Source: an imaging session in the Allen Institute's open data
# A restless middle and a steady floor in one column of mouse visual cortex

A mouse ran for an hour in front of the same eight pictures while 3,709 neurons in its primary visual cortex were recorded. In a band of small, crowded cells partway down the column, 72% of the reliably tuned cells preferred a different picture at the end of the hour than at the start. The larger cells just beneath them mostly kept their preferences. The old responses had not been erased. Late in the hour they came back for one or a few flashes at a time, at nearly all depths together.

The same band was the most active part of the column and lost the most activity when the mouse stopped running. One guess is that it is an input stage, exposed to whatever the eye and body are doing. The cells below it best reported which picture was present, and the cells nearest the surface best reported that the picture had changed.

## The circuit and the experiment

In the textbook account, signals from the eye pass through the thalamus and arrive mainly in cortical layer 4. Layer 4 drives layers 2 and 3 above it, and these stages feed layer 5 below. Layer 1, at the surface, holds a few inhibitory neurons among axons from distant regions.

This five-month-old female carried a fast calcium indicator, jGCaMP8s, tethered within the cell bodies of both excitatory and inhibitory neurons. Eight stacked planes, each 400 µm wide, were imaged 10.7 times a second. Activity is given as the percentage change in a cell's fluorescence, and differences in it as points.

The mouse was in training on a change-detection task. A natural picture flashed for 250 ms, followed by 500 ms of grey, and typically repeated twelve times before another replaced it. A lick within 750 ms of the change earned water, and 19 of the 320 changes brought water for free. Five minutes of grey screen preceded and followed the task, and a short film ended the session. The mouse ran for 91% of the task, and its median speed was 42 cm/s. Unless stated otherwise, visual responses come from moments when it was running and not licking.

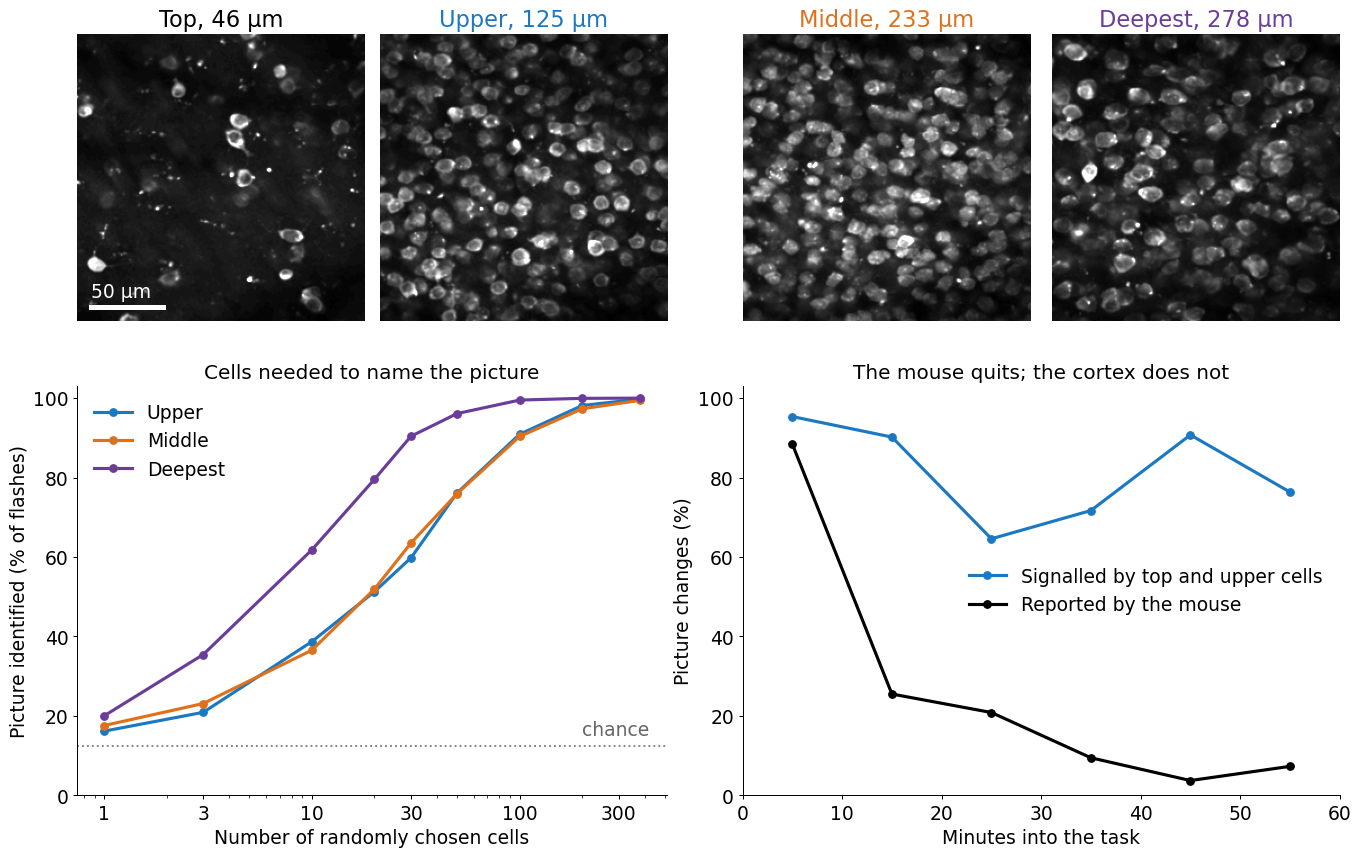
The tissue changed visibly with depth. The top plane, at 46 µm, held only 91 scattered cells, as expected of layer 1 or its lower border. Below it lay the upper planes (85 and 125 µm), two transitional planes, and the middle band (204 and 233 µm). The band held about 600 cells per plane, each 10 to 11 µm across, only slightly smaller and more crowded than those above. The deepest plane, at 278 µm, held 383 larger cells, about 12 µm across.

The middle band looks like layer 4 and the deepest plane like the top of layer 5. However, the recorded depths are too shallow for those layers and would ordinarily put most of the stack in layers 2 and 3. The differences between planes are measured; the layer names are a guess.

## 1. Bursts are rare, and the deepest cells say the most

Most cells took part in vision: 64% responded to at least one picture and 88% distinguished among the pictures. Yet large calcium events, probably bursts of spikes, were rare. To count, an event had to stand five times above the noise, which meant roughly doubling the cell's brightness, so smaller responses are left out. A typical event fell by half in about a tenth of a second. The median cell produced 3.0 a minute during the task, against 0.6 on the opening grey screen. Total spiking, inferred from the fluorescence, differed much less, being only about 30% higher in the task.

A repeated flash drew a large event from only 3.6% of cells. Even its best picture did so in a typical responsive cell on just 8% of flashes. For any one picture, the most responsive tenth of the cells supplied 55% of the summed response.

Event rates climbed from 0.8 a minute at the top to 4.8 at 233 µm, then dropped to 2.1 in the deepest plane. The busiest cells were not the most informative. Identifying the picture on 90% of new flashes took about 100 randomly chosen cells from the middle band or upper planes, but only 30 from the deepest plane (lower left, above). The deepest cells also responded more consistently to the film, with a correlation of 0.32 between showings against 0.16 in the middle band.

A neuron that pools many inputs averages away their fluctuations, which could explain this advantage. Larger cell bodies are easier to measure, but the advantage remained among cells of similar size.

## 2. The middle band changes its picture code within the hour

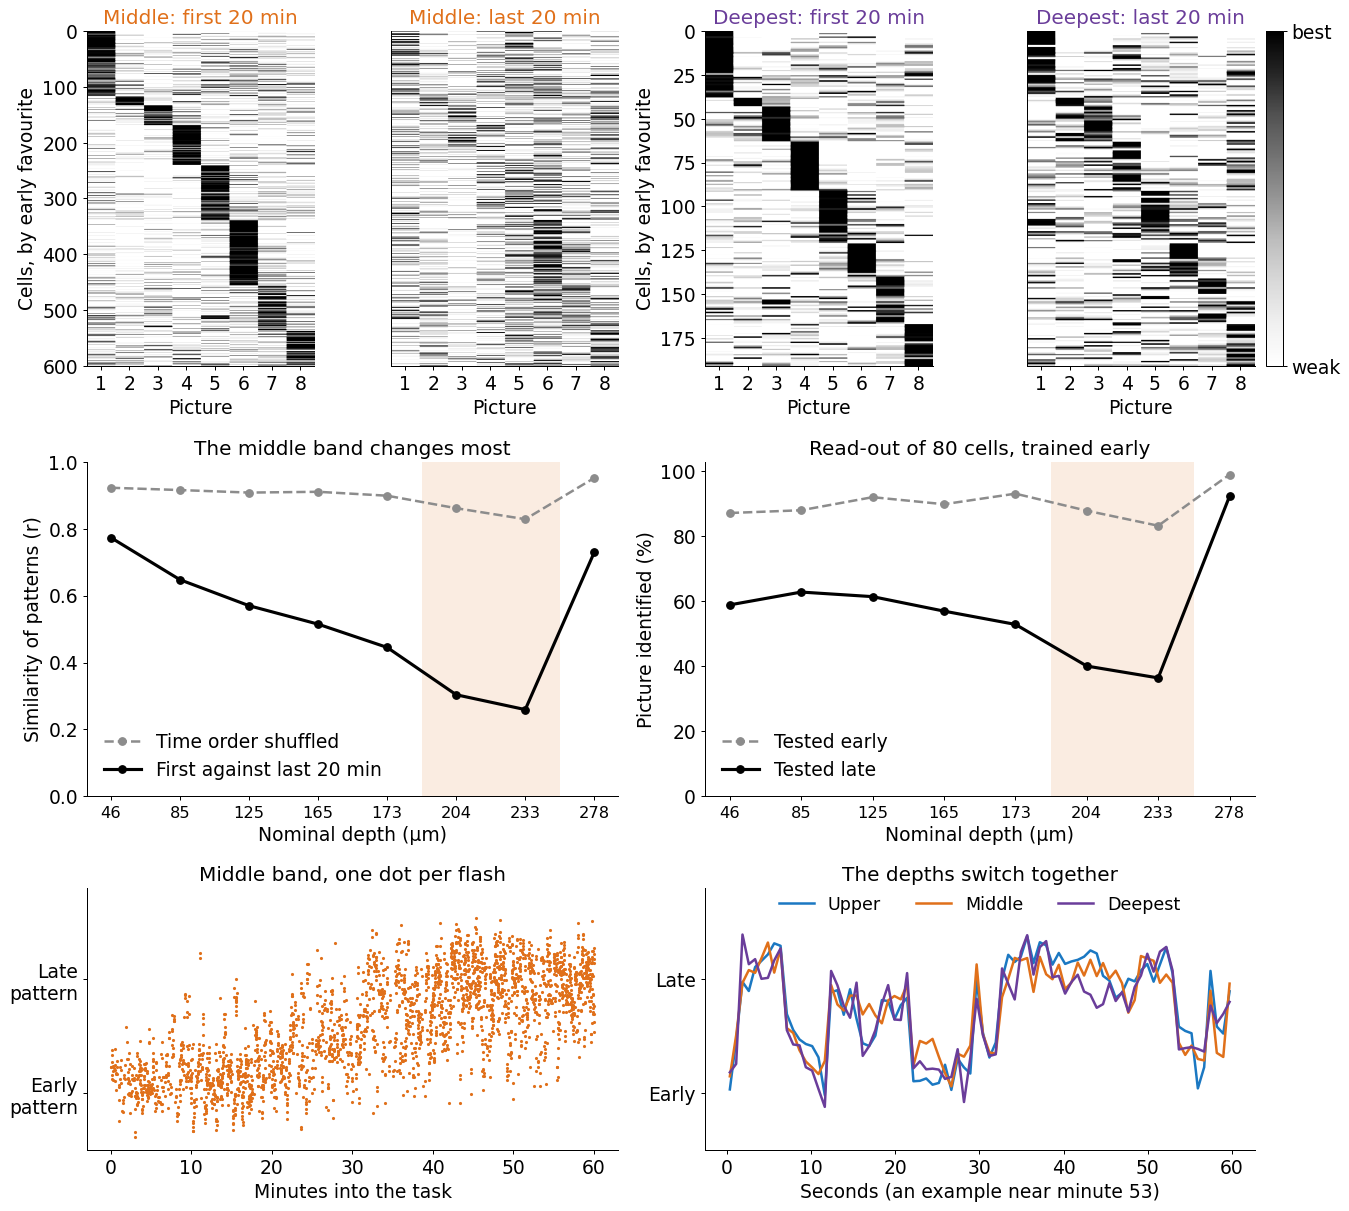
Each picture evoked its own pattern of activity across cells. Between the first and last 20 minutes, those patterns correlated at 0.77 in the top plane. The similarity fell with every step down, reaching 0.30 and 0.26 in the middle band, and then jumped back to 0.73 in the deepest plane. With time order shuffled it was 0.83 to 0.95 everywhere, so noise does not explain the trough.

Single cells changed their preferences, as the top row shows for the more strongly tuned half of the cells. Among 359 middle-band cells with a consistent favourite within each period, 72% switched favourites between periods. The figure was 38% in the upper planes and 34% in the deepest.

This would matter to any neuron listening with fixed synapses. A read-out of 80 cells at 233 µm, trained early, identified 83% of other early flashes but only 36% of late ones. In the top and upper planes it fell from about 90% to about 60%. Only the deepest cells largely escaped, going from 99% to 92%. The middle band had lost no information: a read-out trained afresh on late flashes scored 89%, and the picture-specific responses were as large as before.

The focal planes drifted by at most 1.5 µm, and the cells whose resting brightness changed most were no more likely to change their tuning. The depth profile held with running speed matched between periods, and it appeared in both raw fluorescence and inferred spiking.

## 3. The old code returns within seconds

Slow rewiring would be the exciting explanation, but the cells argue against it. The average pattern moved gradually, mostly between minutes 20 and 45, while individual flashes jumped back and forth (bottom row, above; the right panel shows an especially clear minute, with each depth scaled to its own shift). In the last 20 minutes, 9% of flashes evoked a pattern closer to the early one. On the 51 flashes where shallower cells reverted most clearly, the middle band also returned almost completely to its early position.

These swings were shared across the column. With the slow trend set aside, those at 233 µm correlated at 0.74 to 0.88 with those in every other plane except the top, where the value was 0.30. A swing typically faded over about two seconds. It also carried across a change of picture (correlation 0.33), even though the new picture drove different cells. Some common, quickly reversible variable was deciding which cells each picture excited.

My best guess is the direction of gaze. A small turn of the eye slides the picture across every receptive field at once. Classical simple cells, typical of the input layer, need light and dark in exact positions and would change their favourite picture. Complex cells pool over positions and would be less disturbed. On this reading, the depth profile shows the cortex building tolerance to displacement.

No eye measurements were available to test this, and pupil size or arousal could also be responsible. Behavioural variation is known to contribute to apparent drift in visual cortex (Sadeh and Clopath, 2022). Here the slow shift overlapped with the mouse's loss of interest in the task. Late in the hour, the early pattern returned on 23% of flashes within four seconds after a lick, against 7% of the rest. The fast swings, however, were only weakly related to running speed (correlation −0.20) and did not predict whether the mouse would report the next change.

## 4. One cell in eight fires after the picture has gone

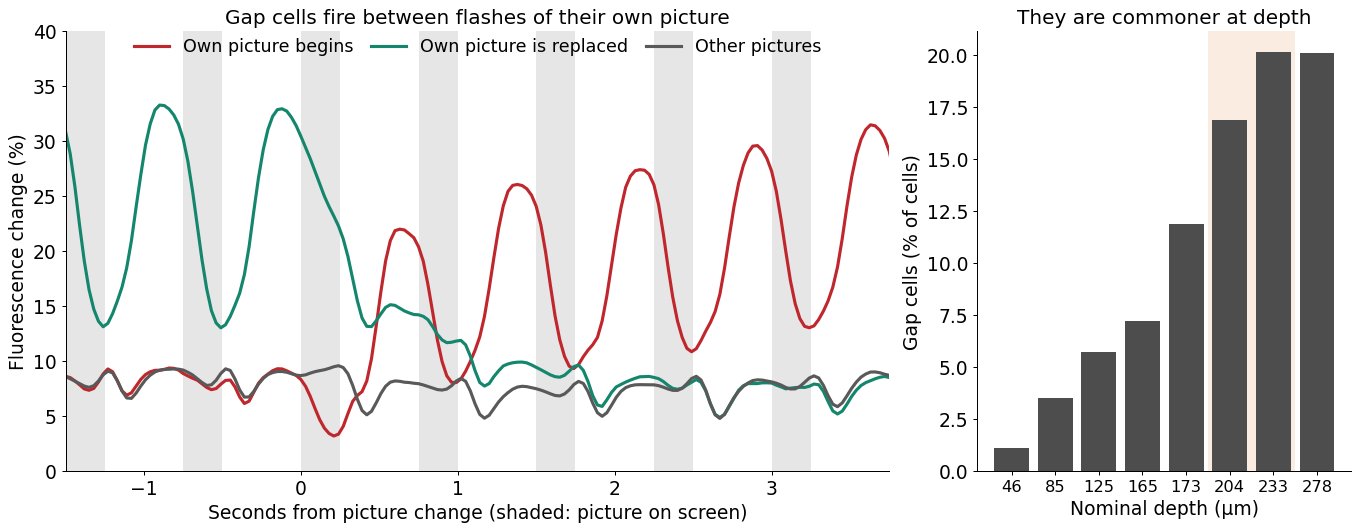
The cortex was not silent between flashes. In 446 cells, 12% of the total against 0.5% expected by chance, activity was higher late in the grey gap than during the picture. These gap cells made up 1% of the top plane, 4 to 6% of the upper planes, and 17 to 20% of the middle band and deepest plane.

They were not simply responding to grey. In 96% of them, gap activity depended on which picture had just vanished. Together they identified that picture in 99% of gaps, using only the last 200 ms before the next flash.

About three quarters of gap cells were first suppressed by their own picture, the one that left them most active. Their average fluorescence level was 4% during that picture, against 9% during others. The cells then rebounded, peaking about 380 ms after the picture disappeared. The fading glow of an earlier response cannot produce such a delayed rise.

The rebound grew with repetition, from a peak of 22% after the first flash to about 30% after the fourth. Some of that is accumulating calcium, but inferred spiking also grew by about a fifth. When the picture was replaced, about 30% of the excess fluorescence remained in the next gap and 10% in the one after. Much of this was lingering calcium too, since only a tenth of the excess spiking survived into the next gap.

This resembles a negative afterimage. Pathways adapted by a picture's light and dark regions would respond to plain grey as though it held the opposite pattern, exciting the very cells that the picture had suppressed. The adaptation could lie in the retina, thalamus or cortex. Late, stimulus-specific responses to flashes have been described in mouse visual cortex (Funayama and colleagues, 2015). These cells hold the information needed to compare one flash with the next, but nothing here shows that the mouse used it.

## 5. The surface cares most that the picture is new

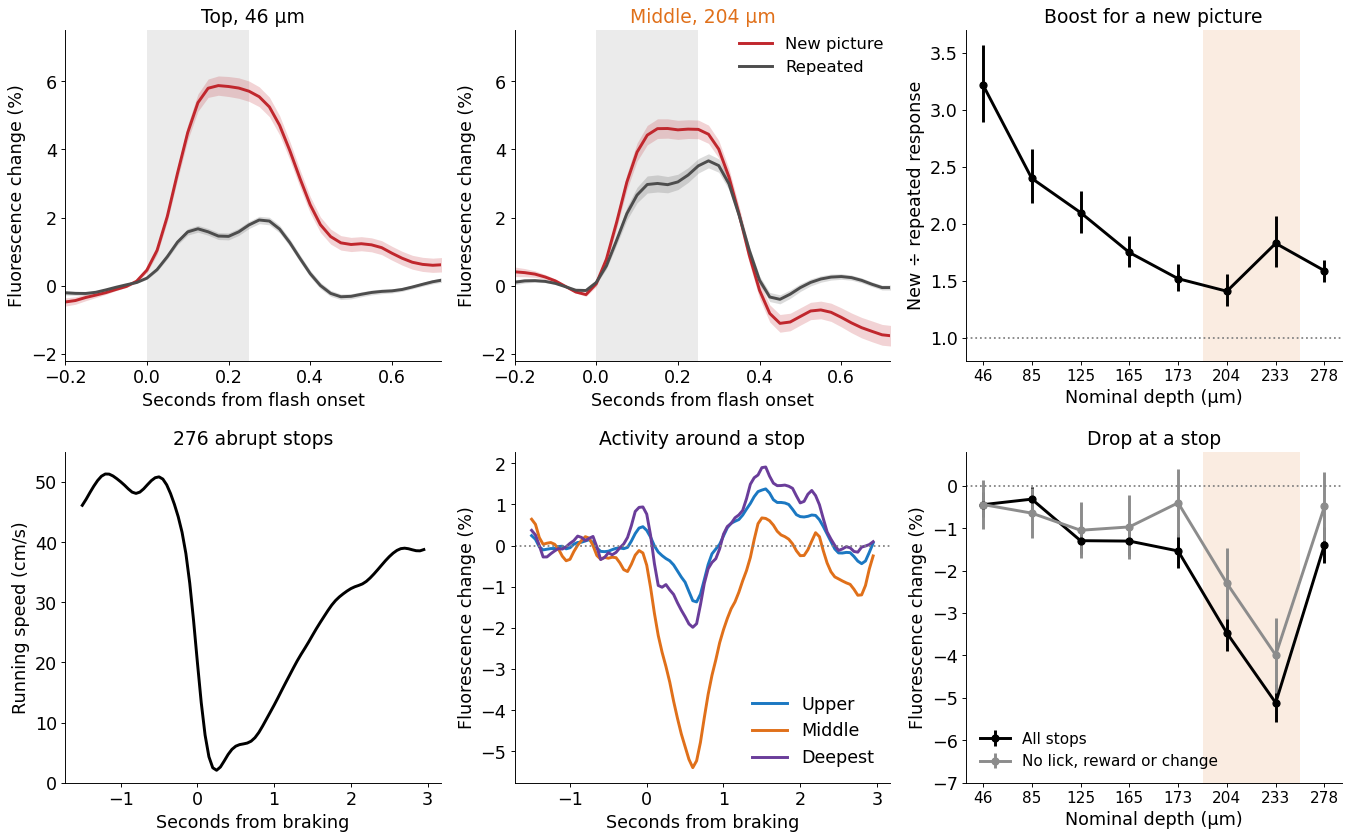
As is usual in this task, a changed picture evoked more activity than a repeated one. The size of that advantage depended strongly on depth. Across 192 changes during which the mouse kept running and did not lick, the first flash evoked 3.2 times the response to later repeats in the top plane. The ratio was 2.4 at 85 µm and fell to 1.4 at 204 µm, recovering to 1.8 and 1.6 in the two planes below. Inferred spiking showed the same profile, from 2.3 at the top to 1.2 at 204 µm. The gradient was present both early and late in the hour. Much of it arose because superficial cells answered repeats so weakly.

One exposure was nearly enough to remove the advantage. From 85 to 204 µm, the second flash already evoked only 1.0 to 1.1 times the settled response. Ordinary responses therefore adapted in a single step, while the gap cells built up over four or five.

The top cells carried the most general change signal. Of these, 36% responded significantly more to changes and none responded less. The share responding more fell to 7% at 204 µm and recovered to a quarter in the deepest plane. A read-out of 90 top cells, trained on seven pictures, ranked a change above a repeat 82% of the time for the eighth. At 204 µm it managed 58% and in the other planes 61 to 76%, where chance is 50%.

The boost followed each cell's preference. At 85 µm, a change enlarged the rise in fluorescence by about 9 points for a cell's best picture and by less than 2 for its worst. In inferred spiking, the worst picture gained almost nothing. This is what would happen if each picture tired the particular inputs that it drives. Depressing synapses can account for much of the adaptation and behaviour in this task (Hu and colleagues, 2021). Depression compounded at each relay away from the input could produce a gradient like this one, though the relays themselves were not observed.

## 6. Braking quiets the middle band

This mouse braked before it licked. On successful trials begun at a run, its speed had halved by 0.26 s after the change, while the first lick typically came at 0.55 s. It also stopped at other times, making 276 abrupt stops during the task.

Within a second of a stop, middle-band activity fell by 4.3 points, more than its average response to a repeated flash (bottom row, above). The upper planes lost 0.8 points and the deepest plane 1.4. The band stood out partly because it had more activity to lose. In proportion, its inferred spiking fell by 24% and that of the upper planes by 17%, while the transitional and deepest planes lost almost none.

The dip could easily be mistaken for a signal of reward or decision. But on 80 stops with no lick, reward or recent picture change, the middle band still fell by 3.1 points, against 0.8 in the upper planes.

Braking also moves the brain, and some cells brightened or dimmed in ways that suggest a shift of focus. Movement of the brain is unlikely to explain the whole dip, however. A middle-band cell lost 10 to 11 points during its preferred picture and only 1 to 2 during its least preferred, so the loss depended on visual drive. One hundred middle-band or deepest cells predicted about half the variance in running speed, against a third for upper cells, although movement may inflate those figures.

Running is known to amplify responses in the visual thalamus (Aydın and colleagues, 2018). A drop in thalamic drive would be felt first by input cells, and a matching drop in inhibition might cushion the next stages. That mechanism is a guess. A blink or eye movement at each stop could also remove visual drive, and early in the hour stops did push the band's pattern almost halfway towards its late form.

## 7. The cortex keeps signalling changes after the mouse gives up

The mouse knew the task. In the first 15 minutes it reported 48 of 67 changes (72%) and licked after only 7% of repeats. After minute 35 it reported 6 of 133 (5%), though it kept running. Before that point, a third of its misses were followed by a lick that came just too late; afterwards only 5% were.

The cortex declined far less (first figure, lower right). A read-out of the 1,081 top and upper cells, set to give false alarms on 5% of repeats, detected 94% of changes in the first period and 80% in the last, with a dip to about 65% between minutes 20 and 30. Over the whole hour it caught 89% of the changes the mouse reported and 79% of those it missed.

The column's response in the first 200 ms was about 12% larger on reported changes, after allowing for picture, speed and time in the session. That estimate is uncertain, ranging from −2% to +25%. Nor did the mouse's mistaken licks follow false signals here: the read-out announced a change on only 4 of 88 such occasions, no more than on other repeats.

Most misses therefore occurred with the evidence present in this patch of cortex. Waning motivation, acting on circuits further downstream, is the likely cause.

## What this column suggests

Activity, instability and the dip at a stop all peaked in the same two planes. Above them, responses grew steadier and more devoted to change. Just below them, a few dozen cells gave a dependable account of the picture even while their neighbours overhead changed preferences. If the middle band really is the input stage, this cortex turns a fluctuating input into more stable outputs over a very short distance.

The evidence comes from one column in one mouse, with a single plane representing the deepest cells and no labels for layers or cell types. The gaze explanation makes a clear prediction: comparing early and late flashes at matched eye positions should restore the middle band's apparent stability.

